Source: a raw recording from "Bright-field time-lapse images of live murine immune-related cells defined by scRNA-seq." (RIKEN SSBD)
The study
The depositors filmed single live mouse cells in bright field, then isolated each with an automated cell picker and assigned its type by single-cell RNA sequencing. One set covers three cell lines (T cell, leukemia, hematopoietic progenitor), apparently imaged as a mixture (inferred from the file name); another covers primary blood CD4+ T, CD8+ T and B cells.

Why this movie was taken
It is one of many recordings in a collection linking label-free images to sequencing-defined cell type, and was not chosen for any event. This cell was typed as the leukemia line. No treatment or stimulus is recorded; medium, temperature and substrate are unknown. Greyscale transmitted light, one focal plane, Nikon Ti2-E, 20x objective; brightness is optical contrast and depends on focus, not a reporter. 30 frames, 1 min apart, 0 to 29 min, none dropped or averaged. The 32 x 32 µm crop (400 x 400 px, 0.08 µm per pixel, enlarged 4x from 100 x 100) appears re-centred on the cell in each frame (inferred), so travel across the dish cannot be read. Contrast is fixed; there is no printed clock or scale bar.

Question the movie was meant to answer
What do the outline, internal texture and position of this cell within the crop look like over 29 min, and do they change?

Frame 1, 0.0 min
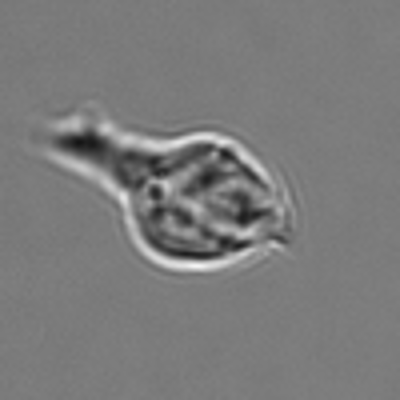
This leukemia cell is polarised rather than round: a body about 11-12 µm across narrows into a blunt process roughly 7 µm long and 4 µm thick. In blood-lineage cells generally, such a shape comes from a cortex of actin and myosin under the membrane. Actin assembly pushes out a thin front, while myosin contraction squeezes the rear into a stalk, or uropod, and drives cytoplasm forward (PMC7073024).

Here the process is probably a uropod, and the thin, faintly ruffled margin with a small spike on the opposite side may be a leading edge. One frame cannot settle the direction, and the stalk could instead be a protrusion. Its far end blurs, so it probably lifts out of the focal plane.

The body holds coarse, mottled texture from refractive differences among nucleus, organelles and vesicles, including a distinct round granule or vacuole near the neck. The nuclear border cannot be traced with confidence. The continuous, smooth outline and lack of widespread blebbing suggest an intact, living cell.

With no stimulus recorded, the movie probes spontaneous behaviour: whether this polarity persists, reverses or collapses over 29 min, and how the contents rearrange. Because the crop follows the cell, any travel has to be read against the faint fixed texture of the background rather than from the cell's place in the frame.

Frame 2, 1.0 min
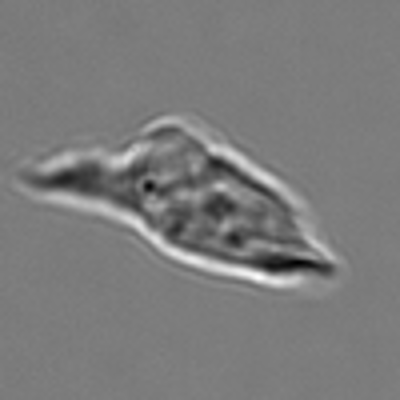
The leukemia cell crawls away from its stalk: measured against the fixed background, its body moves about 12 µm in one minute, wedge first, and the stalk's dark core follows by about the same amount. That makes the stalk the rear and supports the uropod reading. Such speed is within the range of migrating immune cells, which can exceed 10 µm/min (PMC11520405).

As it moves, the cell stretches along its axis from about 22 to 27 µm. The end opposite the stalk, a thin ruffled margin before, is now a pointed wedge, probably pushed out by actin assembly. The body's width falls only slightly, from about 11.4 to 10.6 µm, so its outlined area grows by roughly a fifth. The cell has probably flattened as it spread forward; a volume change need not be invoked, but height cannot be seen.

The stalk's junction with the body is less pinched, and a low, smooth-edged bulge has appeared on the flank just ahead of it. Its sparse texture suggests cytoplasm with few organelles, perhaps a broad bleb or a side lamella.

The round granule stays near the neck as the coarser contents around it rearrange, so it is a useful landmark for the rear.

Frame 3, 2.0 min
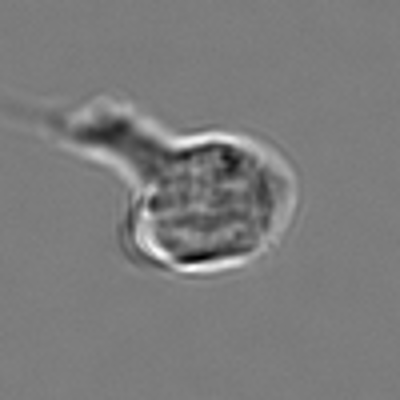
The leukemia cell catches up with its own front. Against the fixed background its body advances about 16 µm in this minute, and its centre now lies within a few micrometres of where the wedge's tip was a minute ago. The wedge has therefore been filled by the arriving body rather than pulled back, as expected when front extension is followed by actomyosin squeezing of the rear. The cell rounds to about 11-13 µm across with a sharply pinched neck. A broad, pale, organelle-poor margin caps the front, perhaps the next lamella, and the flank bulge has been reabsorbed.

The stalk has come along, its swelling also about 16 µm farther forward, and it now bears a thin thread that reaches the crop edge. That thread fits a retraction fibre or membrane tether drawn out behind a moving rear. Its far attachment is out of view, so it does not show that the stalk itself is anchored.

Coarse contents repack into finer mottling, probably as the body thickens. A dark spot beside the neck may be the earlier granule, but its identity is uncertain.

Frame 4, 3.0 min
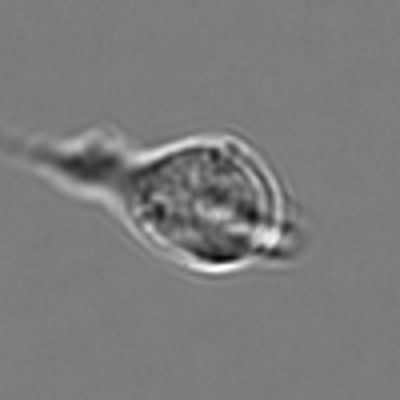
The leukemia cell slows, advancing about 5 µm over this minute after its 16 µm step, and rebuilds its front. The broad pale cap thins to a crescent about 1 µm wide, bounded by two fine lines, while a blunt knob some 2-3 µm across pokes out at one corner. Protrusion has probably shifted from a broad margin to one local site. The inner line could be an older cortex left behind as membrane lifted in a bleb, or simply the edge of the organelle-rich interior. The knob is blurred, so it may rise out of focus, and it could be a bleb or an actin-driven pseudopod.

At the rear, the rounded shoulder beside the neck flattens and the body tapers into the stalk like a teardrop. The stalk's swelling keeps its distance of about 10 µm from the body's centre, so the rear is keeping pace with the front, and its thread persists behind it. This fits a uropod that is dragged forward under tension. A dark spot remains beside the neck, probably the same granule, so the rear contents are holding their place.

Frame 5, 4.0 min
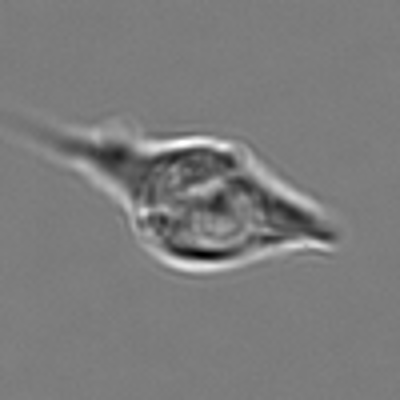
The leukemia cell nearly stops, its body shifting only about 2 µm, while it pushes out its front again: where the blunt knob stood, a tapered wedge about 6-7 µm long now ends in a narrow tip. The knob was probably the start of this protrusion, so an actin-driven pseudopod becomes likelier than a simple bleb, although a bleb later filled with actin remains possible. The pale crescent has gone, and only a kink marks its former corner, so that margin was probably drawn into the wedge's flank. After the wedge at 1 min, filled by the body at 2 min, this second one on the same side suggests repeated protrusion on a lasting axis, with extension and body movement partly separated in time.

At the rear, the stalk's swelling lies about 2 µm closer to the body and the neck broadens, while the thread persists. Stalk contents are probably being drawn into the body, as in uropod retraction.

Inside, a pale diagonal cleft and a rounded contour near the front have emerged, possibly a folded or lobed nucleus, though focus could contribute. The dark granules stay beside the neck.

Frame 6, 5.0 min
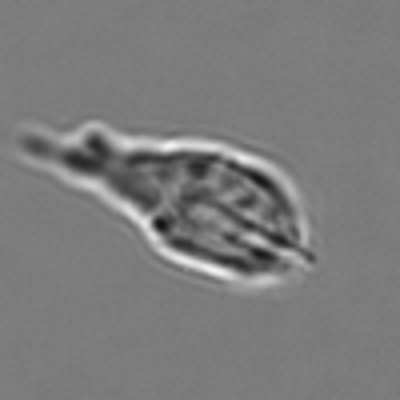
The leukemia cell surges forward about 19 µm in a minute, the longest step so far, and its pointed front becomes a broad, rounded one about 8-9 µm across. The front's tip lies about 17 µm ahead of the previous one, so the wedge was not simply stalled and filled: the leading edge and the body advanced together. Actin growth at the front and contraction behind it probably combined, pushing cytoplasm and organelles into a widening front. Measured against the background, the earlier pause therefore ended in a run along the same axis.

A straight dark line about 9 µm long now runs through the front half and ends in a short spike past the margin. It may be a membrane fold or ridge left from the wedge, or a stiff cytoskeletal bundle; bright field cannot decide.

At the rear, the stalk has travelled about 17 µm with the body, so it is not held in place. The thread that reached the crop edge now ends in a blunt tip, and the stalk is lumpy, with a distinct side knob. The thread may have let go and recoiled, or left focus. The dark granule stays beside the neck, but the cleft and rounded contour are gone, weakening my lobed-nucleus suggestion.

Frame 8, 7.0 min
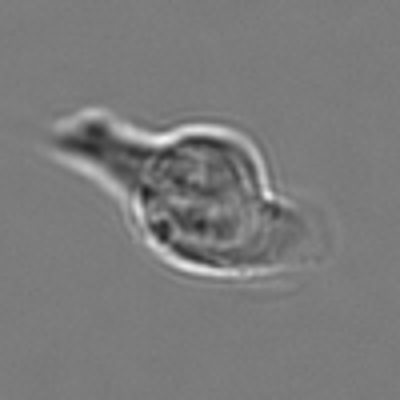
The leukemia cell pauses after its surge, moving only about 2 µm over two minutes, and spreads a thin new front while its body gathers behind it. By 6 min a finely ridged veil edges past the body, and by 7 min it is a smooth, nearly transparent sheet about 5 µm long. Its faintness and lack of organelles suggest a flat lamella, probably built by branched actin, although a bleb remains possible. The dark line vanished within a minute, favouring a transient fold over a stiff bundle.

The body rounds to about 11 µm and sharp notches mark its junctions with sheet and stalk. Cortical contraction probably holds the bulky contents back while the front spreads, as at 4 min, when a wedge also grew from a halted body. A rounded inner contour could be the nuclear edge, but focus fringes may contribute.

The thread again reaches the crop edge at 6 min and remains faintly visible at 7 min, so it probably left focus at 5 min rather than letting go. The stalk lengthens again after looking short at 6 min, so its retraction is not steady. Dark granules still sit at the rear.

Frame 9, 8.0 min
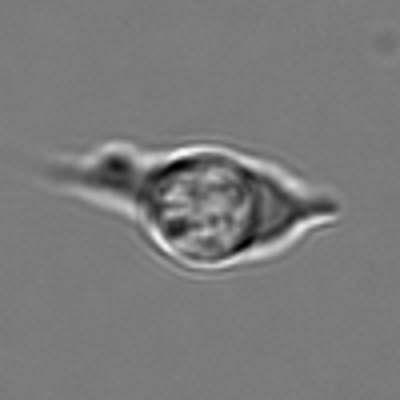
The leukemia cell starts to move again, advancing about 8 µm front-first, and gathers its thin front sheet into a cone. Where the nearly transparent lamella lay, a thicker, organelle-poor wedge now extends about 7 µm past the body and ends in a narrow tip some 3 µm long. The sheet's sides probably retracted or folded together while its tip kept growing, because that tip lies about 8 µm ahead of the sheet's former edge. This favours an actin-supported lamella over a bleb, which would more likely round up. Overall length hardly changes, so front and rear have advanced together. As at 1 and 4 min, a wedge forms opposite the stalk.

The mottled contents pack into a disc about 8-9 µm across, sharply set off from the clear front. The nucleus may fill much of it, but a dark granule lies within the outline, either over the nucleus or among packed organelles.

The stalk's knob now sits about 2 µm closer to the body, while the blurred tail and faint thread remain. The rear is therefore drawn forward slightly faster than the body, as in uropod retraction.

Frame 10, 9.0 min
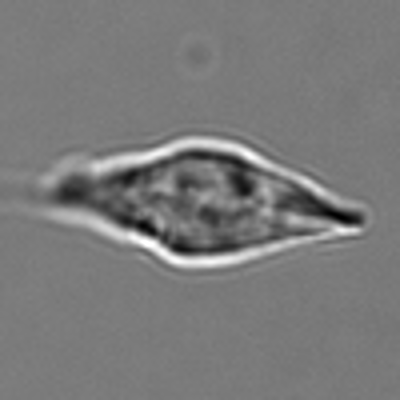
The leukemia cell runs: its body advances about 15 µm in this minute, tip first, while it stretches back into a spindle, as at 1 min, and its sharply bounded disc of contents disperses along the axis. A defocused speck outside the cell falls back by the same distance in the crop, as a stationary object should. The narrow front tip persists, and the distance from it to the stalk's knob grows from about 18 to 23 µm, while the body slims only slightly. Actin-driven extension at the tip probably leads, and cortical constriction at both shoulders relaxes.

Mottled material now fills the former neck and reaches the base of the front wedge. Fine streaks converge on the tip, perhaps membrane folds or aligned cytoskeleton. The disc's loss weakens the idea that it outlined the nucleus, which may instead have deformed or left focus. Several dark granules are present, but the earlier one cannot be matched securely.

The knob lies farther behind the body and the blurred tail still reaches the crop edge. The knob has still moved about 12 µm forward, so the rear lags the front but does not hold it back.

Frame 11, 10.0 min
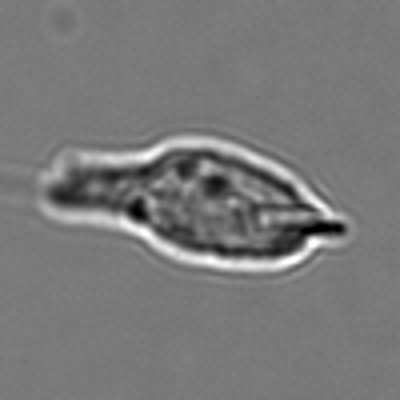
The leukemia cell keeps running, about 11 µm farther along the same axis, and pours its contents forward into the wedge while its rear narrows into a stalk. Overall length stays near 23 µm, but one front flank swells almost to the tip, leaving only about 2-3 µm of spike exposed. Behind, a neck now sets off a cylinder about 5 µm wide and 7-8 µm long. Cortical contraction there probably drives cytoplasm forward, as in uropod-led squeezing, with local actin growth also widening the front. The stalk's end advances about as far as the body, so this is whole-cell translocation and not only stretching.

A straight, paired line runs back from the spike into the body. This repeats the 4-5 min sequence, when a filled wedge also left a line and spike, so a membrane fold or ridge formed by the wedge is likely, though a cytoskeletal bundle remains possible.

The faint tail persists, and a dark granule again sits at the neck. The defocused speck has shifted about 11 µm rearward in the crop, exactly as the background has, so it is stationary and the cell is the part that moved.

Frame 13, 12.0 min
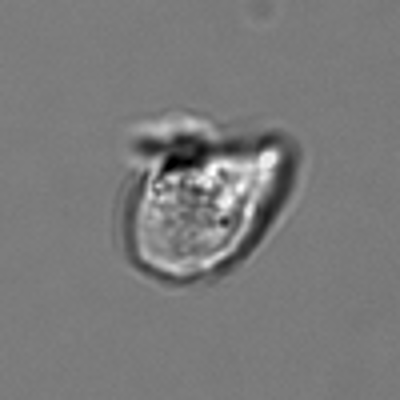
The leukemia cell makes one more forward step and then abruptly loses its long axis. By 11 min it has run about 17 µm farther, still about 24 µm long, with stalk, knob and faint tail in place. Its front line has opened into a paired-edge band about 7 µm long, running into a forked tip, which favours a membrane fold or ridge over a single stiff bundle.

At 12 min the cell in view is a compact cup about 11-13 µm across with one pointed corner, and it lies about 32 µm behind the 11 min position. The stationary speck, absent at 11 min, is back in view. The jump runs straight back along the former path, at about twice the speed of any forward step here. If this is the same cell, its front lost adhesion and an elastic rear tether, like the tail seen at 11 min, probably snapped it backward. The blurred lobe along one side, perhaps the stalk folded or tilted, lies within about 4 µm of where the knob lay at 9 min, which fits recoil toward an old anchor.

The jump is as wide as the crop, however, so a switch to another cell is a serious alternative. The outline's contrast has also reversed, so the cell has tilted or left focus, and front and rear cannot now be assigned.

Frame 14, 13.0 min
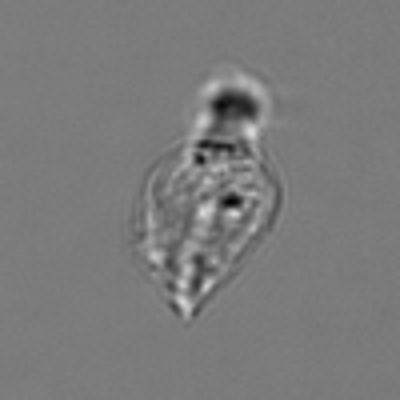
The leukemia cell is two-ended again, but its axis now lies about 90° from that of the 11 min cell. A body about 11 µm wide tapers to a point at one end and narrows at the other into a stalk about 5 µm wide, for a total length near 20 µm. The stalk emerges where the blurred lobe lay at 12 min, so that lobe was probably the stalk, folded or tilted. Polarity itself returned quickly, but the old direction did not: the cell has turned a corner within two minutes, or a different cell is in view.

One detail favours the same cell. The stalk's end lies within about 1 µm of where the stalk's knob lay at 9 min, as if the rear had recoiled to an attachment there and the body had then swung round it. A coincidence cannot be excluded.

The stalk's rounded end is out of focus, so it is raised above the focal plane, and no clear thread is visible. Streaks again converge on the pointed end, fitting membrane folds or aligned cytoskeleton in a renewed wedge. Dark granules sit beside the neck as before, while a larger one lies mid-body; its identity is uncertain.

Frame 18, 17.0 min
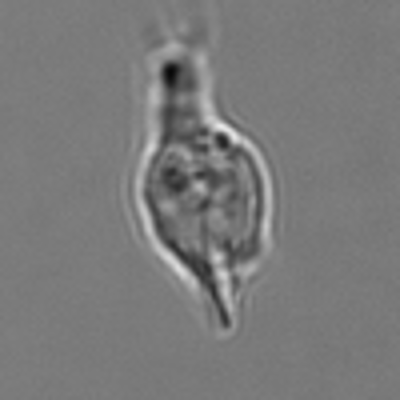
The leukemia cell begins a second run, along its new axis, and keeps its stalk. By 14 min the pointed end has drawn out into a thin, curved spike, the cell is about 21-22 µm long and its body has moved about 3 µm. The stalk's end has not moved, so the cell is stretching from a held rear. By 15 min the spike is gone and the body is round, leaving only a faint, out-of-focus lobe there. The body has advanced about 5 µm and its edge almost reaches the spike's former tip, so the spike was probably filled as much as retracted, and the stalk follows by about 4 µm.

A broad wedge with a clear, rounded tip follows at 16 min as the whole cell advances about 11 µm, then narrows to a spike about 5 µm long by 17 min after another 7 µm. This favours wedge folding or side retraction around a persistent tip.

At 16 min mottled contents fill the stalk's base, but by 17 min a stalk about 7 µm long is restored, so the rear constriction relaxes and reforms while the rear keeps pace. Faint streaks trail beyond it, perhaps retraction fibres. A dark granule now sits on the neck's opposite side, through rolling, internal movement or a different granule.

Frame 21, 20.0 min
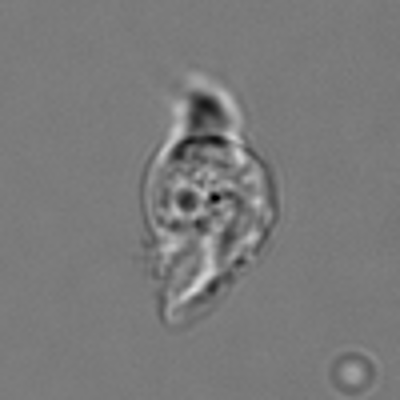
The leukemia cell finishes its run and is then thrown back. By 18 min it has advanced about 14 µm as its flanks draw into a smooth teardrop, with paired lines running from the tip deep into the body. At 19 min, 5 µm farther on, the mottled contents round up behind a clear crescent, leaving two short prongs. Paired lines followed by a forked tip repeat the 10-11 min sequence, supporting membrane folds or ridges with local attachments. A thick tail trails from the stalk to the crop edge.

By 20 min the cell lies about 25 µm back along this path, without the tail. Its stalk's end is within about 2-3 µm of where it was at 17 min. As at 12 min, a front that lost adhesion and recoiled on a stretched rear tether would explain this. The compact dark granule and larger round structure seen at 18 min are again mid-body, which favours the same cell, although another cell is not excluded.

The front at 20 min is a broader, organelle-poor wedge bent to one flank, with fine ruffles along both margins. It may be new, actin-driven growth or a front distorted by the recoil. The stalk has shortened from about 7 to 4 µm. Focus changed too, so whether the tether was released, shortened or hidden is unclear.

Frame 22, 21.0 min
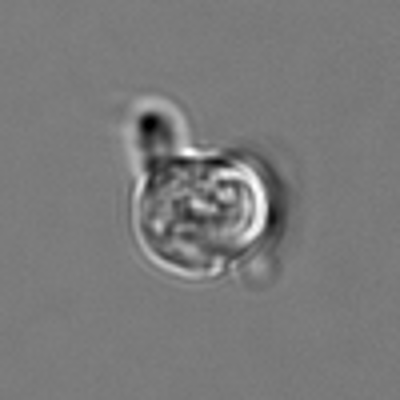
The leukemia cell collapses its front within a minute but keeps its stalk. The organelle-poor wedge is gone, and length falls from about 20 to 14-15 µm as the body gathers into a round mass 10-12 µm across. Against the fixed background the body moves about 6 µm sideways and back toward its stalk, so this front is withdrawn and not filled from behind, unlike the wedge at 2 min. Cortical actomyosin probably pulled the contents together after the wedge lost adhesion, although tilting could exaggerate the shortening. This resembles 12 min, but the stalk remains recognisable, now at one shoulder, so such collapses need not erase polarity.

One flank carries a thick crescent with a shadow outside it, probably a steep or raised margin. Because outline contrast has reversed, focus contributes, and neither the compact granule nor the larger round structure can be followed.

A faint, defocused disc touches the former front. It could be a bleb, or the speck seen about 10 µm farther off at 20 min if that speck was drifting; a stationary one would have left the view. It therefore gives no sign that the cell advanced.

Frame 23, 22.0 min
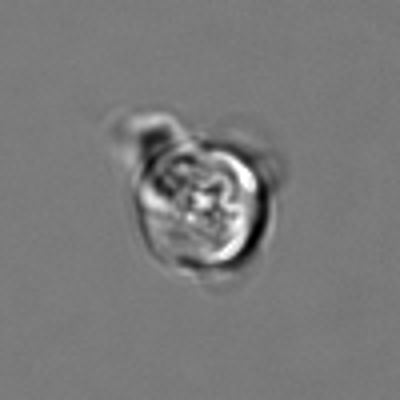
The leukemia cell stays gathered for a second minute, with a body still about 10-11 µm across and no new wedge, whereas after 12 and 15 min an extension was back by the next frame. Cortical tension probably still outweighs protrusion, or the front has yet to regain a foothold. The stalk survives but looks shorter, down from about 4-5 to 3 µm, and its blurred end bends to one side. It may be partly withdrawn or tilted out of focus, so polarity is reduced rather than lost.

Inside, coarse contents now occupy the stalk side and centre, leaving a smoother, finely streaked zone on the side away from the stalk. That zone could be organelle-poor cytoplasm where a new front might form, although the outline's contrast has changed again, so focus contributes. A scalloped inner contour might be a folded nuclear edge or packed organelles.

The faint disc is no longer distinct; only weak fringes remain nearby, leaving both bleb retraction and a passing speck possible.

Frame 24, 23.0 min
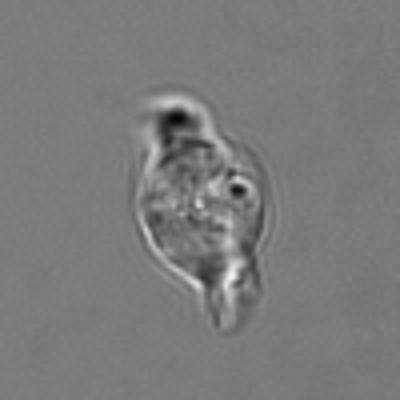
The leukemia cell re-extends along its old axis after two gathered minutes, lengthening from about 15 to 19-20 µm while its body stays 10-11 µm wide. A new front about 4-5 µm long projects opposite the stalk, so polarity outlasted the pause. Actin-driven protrusion has probably regained a foothold as cortical tension eased, although a change of tilt may add some length.

This front is a cleft or folded wedge, with a narrow spike beside a thicker, textured lobe. It lies to one side of the smooth zone I suggested as a front site at 22 min, so that zone was only a rough guide.

The stalk straightens and swells at its base to about 5 µm, which weakens the idea that it was being withdrawn; its dark end remains out of focus. A compact dark granule, about 1 µm across, now stands out at the flank and may be the mid-body granule from 20 min, but it could not be followed through the collapse.

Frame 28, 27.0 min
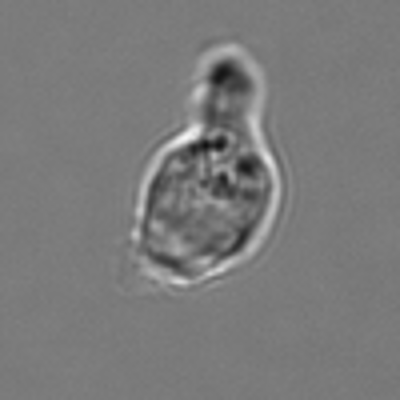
The leukemia cell advances a little and then stalls as a blunt-fronted form on a persistent rear stalk. By 24 min the cleft wedge is gone and the body has moved about 5 µm toward it, while the stalk's end has shifted by less than 2 µm, so the stalk lengthens from about 4 to 7 µm. Contents probably flowed forward into the wedge while the rear was held. The 22 min shortening was therefore temporary withdrawal or tilt, with polarity retained.

The body rounds to about 10 µm by 25 min, no long wedge forms through 27 min, and the cell drifts only a few micrometres. The front is not idle: a faint veil at 24 min gives way to a bright fold at 25 min, a ragged ruffled margin at 26 min and another veil at the opposite corner by 27 min. Thin actin-driven lamellae probably probe and fold back without enough adhesion to draw the body forward, in contrast to the runs before 12 and 20 min.

By 27 min dark granules cluster beside the neck, leaving smoother contents ahead. In migrating T cells, endosomes and lysosomes gather at the uropod (PMC13503823), and in a leukemic B-cell line endocytic vesicles do the same (PMC9763939). These granules could be such organelles, with the nucleus in the smoother zone, but focus changes and no border is secure.

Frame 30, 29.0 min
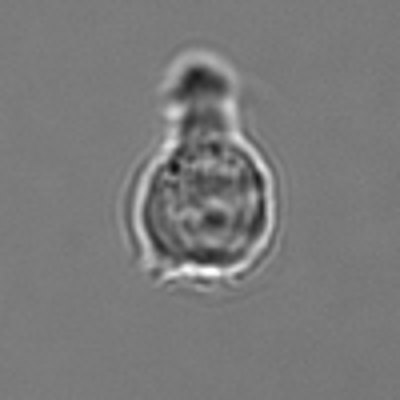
The leukemia cell makes one more brief attempt at a front, then gathers again while its stalk holds. By 28 min the corner that carried the veil has drawn into a pointed, ridged process about 4 µm long, and a separate thin, organelle-free veil extends 2-3 µm beside it. By 29 min both are gone, leaving short prongs and a bright, folded margin. Actin-driven sheets probably folded back without firm adhesion while cortical tension kept the body round, about 11 µm across. The body shifts less than 2 µm over these two minutes, so the attempt produces no travel.

The stalk stays 6-7 µm long with a blurred end, so rear constriction outlasts each front. One dark granule remains at the neck's shoulder as the others fade, perhaps out of focus. A round spot reappears in the smoother zone; it could be a nucleolus or vacuole, but focus fringes leave my nuclear reading unproven.

Over 29 min, the movie shows a front remade within minutes, two front-first runs of about 100 and 43 µm that each end in a sudden backward jump, and a stalled phase from 20 min on. The axis holds within each run but turns by about 90° after the first. Whether one cell was followed across the jumps remains uncertain.

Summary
This leukemia cell crawls with a stalk behind it, probably a uropod held by actomyosin contraction, while it repeatedly builds, fills and loses an actin-driven front. Measured against the faint fixed background, it runs about 100 µm in the first 11 min, front first, in bursts of up to about 19 µm per minute separated by near-halts (3-4, 5-7 min). Wedges often grow during a halt and are then filled as the body catches up (1-2, 4-5 min).

At 12 min the cell in view lies about 32 µm back along that path, compact and out of focus. By 13 min it is two-ended again with its axis turned by about 90°. A second run of about 43 µm follows (13-19 min) and ends in a 25 µm backward jump at 20 min. From then on the stalk's end stays within about 5 µm and the body only shifts around it, although veils, ruffles and a cleft wedge keep forming (20, 23-28 min).

The jumps fit a cell that loses its front adhesion and recoils on a rear tether. The first is as wide as the crop, so a switch to another cell cannot be excluded. Actin, myosin and adhesion were not measured.

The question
Outline and texture clearly change. The cell is polarised at 0 min, blunt-fronted at 5 min, about 24 µm long at 11 min, rounded to about 14-15 µm at 21 min, and stalked again, about 19 µm long, at 29 min. The mottled contents repack, and dark granules often lie beside the neck (0, 5, 10, 29 min), but focus changes, especially at 12 and 20-23 min, prevent secure tracking of granules or nucleus. The cell's place within the crop says nothing, because the crop is re-centred. Its travel can nevertheless be recovered from the background, assuming the plate returned to the same place each minute; a stationary speck at 8-12 min gives the same answer. Cell type was assigned after imaging, so if the crop changed cells at 12 or 20 min, the leukemia label may cover only the last part. One cell cannot show what is typical of the line.

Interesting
1. Both runs end in a sudden backward jump (11-12, 19-20 min). Each time the stalk's end returns to within about 1-3 µm of where it lay two to four minutes earlier (9 and 13 min; 17 and 20 min), and at 20 min the granules resemble those at 18 min. I moderately favour recoil on a tether anchored near that spot over a switch of cell. The uncropped movie would decide; faster imaging with a membrane label would show the tether.

2. The axis turns by about 90° between 11 and 13 min, after the first jump, and then holds to within about 30° until the collapse at 21-22 min. If it is one cell, losing the front may have freed the body to swing about its stalk and start a new front elsewhere. Front and uropod markers such as F-actin and CD44 would test this.

3. Straight, often paired lines run into the front's spike (5, 10-11, 18 min), and the 5 min line vanished within a minute or so. They could be membrane folds left by collapsing sheets, or cytoskeletal bundles. I moderately favour folds. Fast three-dimensional imaging with membrane, actin and tubulin labels would separate these.

